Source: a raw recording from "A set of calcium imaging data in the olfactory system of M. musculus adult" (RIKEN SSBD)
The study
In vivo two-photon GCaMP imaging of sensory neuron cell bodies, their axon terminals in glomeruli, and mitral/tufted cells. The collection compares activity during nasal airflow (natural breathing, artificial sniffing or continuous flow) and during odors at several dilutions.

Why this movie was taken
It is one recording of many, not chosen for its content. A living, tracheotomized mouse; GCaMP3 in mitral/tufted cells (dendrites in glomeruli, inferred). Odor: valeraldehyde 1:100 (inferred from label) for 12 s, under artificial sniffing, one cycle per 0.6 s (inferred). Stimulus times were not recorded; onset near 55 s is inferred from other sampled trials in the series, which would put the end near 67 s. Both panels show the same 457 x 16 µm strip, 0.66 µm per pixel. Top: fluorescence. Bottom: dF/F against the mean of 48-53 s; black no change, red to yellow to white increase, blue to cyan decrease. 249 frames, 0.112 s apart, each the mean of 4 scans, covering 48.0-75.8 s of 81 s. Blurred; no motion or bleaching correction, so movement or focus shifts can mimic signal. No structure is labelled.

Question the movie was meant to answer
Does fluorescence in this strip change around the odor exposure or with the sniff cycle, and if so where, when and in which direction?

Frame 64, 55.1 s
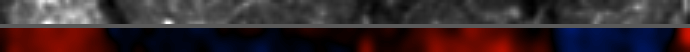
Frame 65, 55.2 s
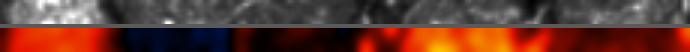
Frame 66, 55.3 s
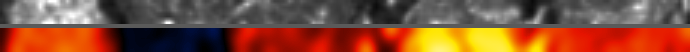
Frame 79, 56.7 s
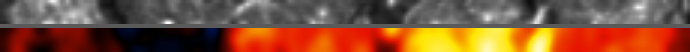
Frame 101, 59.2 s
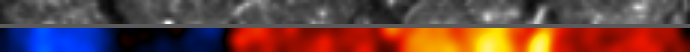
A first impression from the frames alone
Odor excites, then silences, the same mitral/tufted dendrites, and the silence outlasts the odor. The same neuropil rises about 45%, crosses baseline near 58.3 s, sinks to -39% and loses its sniff rhythm. It recovers over sniffs only from about 70 s, roughly 3 s after the other groups lost their odor pulses, and nears its old level about 7 s after odor end. Excitation and suppression share nearly one footprint, so one glomerulus probably switches sign. Withdrawn sensory drive and lateral inhibition both remain possible. Suppressive odor responses are known; the slow sign change with erased airflow coupling is the less expected part.

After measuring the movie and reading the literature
One glomerulus flips from odor excitation to silence
In four of four recordings of the same odor in one mouse, one patch of olfactory-bulb neuropil brightens for about 3 s, then dims well below its resting level, loses most or all of its sniff-locked flicker, and starts to recover only 2-3 s after the odor is gone; the cause was not tested, but the timing fits a temporary loss of sensory input better than inhibition from the visible neighbours.

What could not be tested comes first: there is no sensory axon or glutamate signal, no blank, no second odor or dilution, and no record of odor washout. Everything below about cause is inference.

A glomerulus can answer an odor and then fall silent while the odor is still there. In this movie one bright neuropil patch rises to +47%, crosses its resting level 2.8 s after odor onset, sinks smoothly to about -40% and stays there past odor end. Its sniff-locked flicker drops to the noise floor. Its neighbours keep flickering, so sniffing continued and the method works. They switch off at 67.2-67.5 s; this patch begins to recover at 70.2 s and is half recovered at 72.1 s.

The sign change and the outlasting dip occur in four of four trials; the rhythm is erased in three and reduced to 16% in the fourth, trial 15. Clipping, saturation, movement and bleaching do not explain it. Every pixel in the patch does both, so one glomerulus changing sign is a fair inference, though mixed cells could hide below the resolution. The exact percentage depends on detector offset.

What silences it? Inhibition from the visible neighbours should lift when they stop. The patch instead falls with a 2-3 s time constant and waits another 2-3 s. The most strongly excited region, D, also dips after odor in four of four trials. When the rhythm first returns it is early by 82-120 ms, as during odor, or 54-116 ms after subtracting control region E; simulated ramps do not produce this. These points fit sensory neurons that adapt or stop firing, taking the airflow drive with them, at about 55%.

Measurements against this reading: neighbours driven for 12 s do not collapse; the patch's rhythm is still present when its mean is already far below rest; region B is a weak example of inhibition, damped in only three of four; and controls drift, leaving only 14-37 ms of phase shift against B once amplitude is back. I therefore drop the claim of a lasting timing trace. Lingering odor, local presynaptic inhibition and an unseen slow inhibitor remain open.

The nearest paper opened, PMC8059884, already reports excited-then-suppressed glomeruli, adaptation at high concentration and suppression that follows loss of glutamate. A preprint favours inhibition (PMC11908152). Lecoq 2009 and the source paper could not be read. What I did not find in print is the early-phase return of airflow coupling after odor. Imaging sensory axons here across dilutions, with measured washout, would decide.

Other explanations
RIVAL 1: lateral inhibition from other glomeruli (about 20%). For: odor-timed; PMC11908152 models high-affinity glomeruli being pulled down this way. Against: A falls over seconds after all visible regions have risen, and recovers 2-3 s after they stop. Unseen glomeruli or slow GABA-B inhibition are not excluded. Region B as an example of prompt release is weak: its mean hardly changes during odor (-0.04 to +0.03), its rhythm is damped in 3 of 4 (0.68, 0.68, 0.66; trial 11 is 1.03), though it rises at odor end in 4 of 4.

RIVAL 2: intraglomerular inhibition, presynaptic GABA-B/D2 block of axon terminals, or slow M/T after-hyperpolarization (about 20%, or a contributor). For: slow, local, would also explain D. Against: self-driven inhibition should fade with its drive, yet A stays near its floor for over 5 s (inference). Only sensory axon imaging would separate this from sensory loss.

RIVAL 3: odor acting as a receptor inhibitor in A (about 3%). Against: the first response is a large excitation in 4 of 4.

RIVAL 4: artefact of movement, focus, bleaching, clipping or haemodynamics (under 2%). Against: four repeats, sharp footprint, small shifts, recovery, no clipping. Haemodynamics could alter the size of the dip; not measured.

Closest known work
NEAREST OPENED: PMC8059884 (opened), Moran et al. 2021. Same: excited-then-suppressed glomerular responses (3.5% of glomerulus-odor pairs for glutamate input); higher concentration turns sustained input into adapting input; M/T suppression goes with glutamate below baseline; sensory adaptation named as a possible cause. Different: 2-4 s odors; in the passages I read, no loss and early-phase return of airflow coupling and no silence outlasting odor by seconds. LEFT AS NEW: that early-phase return after odor, in one glomerulus.
- PMC6666444 (tried, not open), Lecoq et al. 2009, 'Peripheral adaptation codes for high odor concentration in glomeruli': closest mechanism by title; contents unverified.
- PMC11908152 (opened), 2025 preprint: M/T glomeruli lose response or are suppressed at high odor levels, the sensitive ones most; it attributes this to inhibition and says the decrease is not rapid adaptation.
- PMC8474650 (opened): polarity change in 18/500 M/T glomerular measurements, but between repeated pulses; input stable.
- PMC5719977 (opened): mitral cells adapt to about 50% over 15 s of odor.
- PMC7335155 (opened): receptor antagonism in mixtures; a different phenomenon.
- PMC13116878 (opened): resting glomerular activity driven by sensory spiking and airflow, which supplies the drive that could be lost.
- PMC7378796 (opened): sniff locking; source of the Iwata reference.
- PMC9352350 (opened): sensory tuning; not informative here.
- PMC3761593 (tried, not open).

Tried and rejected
- Movement, bleaching, saturation, spliced frames, black-level clipping: not supported.
- Could projection, averaging or excerpting produce it? The 4 um blur is small beside a patch of about 45-50 um, and 4-scan averaging (0.112 s) leaves over 5 samples per sniff, so neither makes a dip or erases a rhythm that the same fit finds in E and D at the same time. Neuropil averaging can hide different cells with opposite responses. The dF/F sizes depend on uncorrected offset. The excerpt stops at 75.8 of 81 s, so full recovery of A and D is unseen. Odor times are inferred from the signals themselves.
- Separate 'on' and 'off' pixels: none at this resolution; zero crossings agree within 0.4-1.4 s across A and its edges.
- Fast lateral inhibition from visible regions as sole cause: disfavoured by timing.
- Odor depletion as the reason trial 15 is milder: not supported, D's response there is larger.
- Phase shift as a fitting artefact of the rising baseline: simulated shift -8 to -2 ms.
- Persistent phase memory at full amplitude: mostly given up, because controls also drift (E +4 to +42, B +32 to +57 ms at 74-75.8 s).
- A reliable phase in A at 67.5-69.5 s, or in D after odor: not measurable in most trials (errors of tens to hundreds of ms).

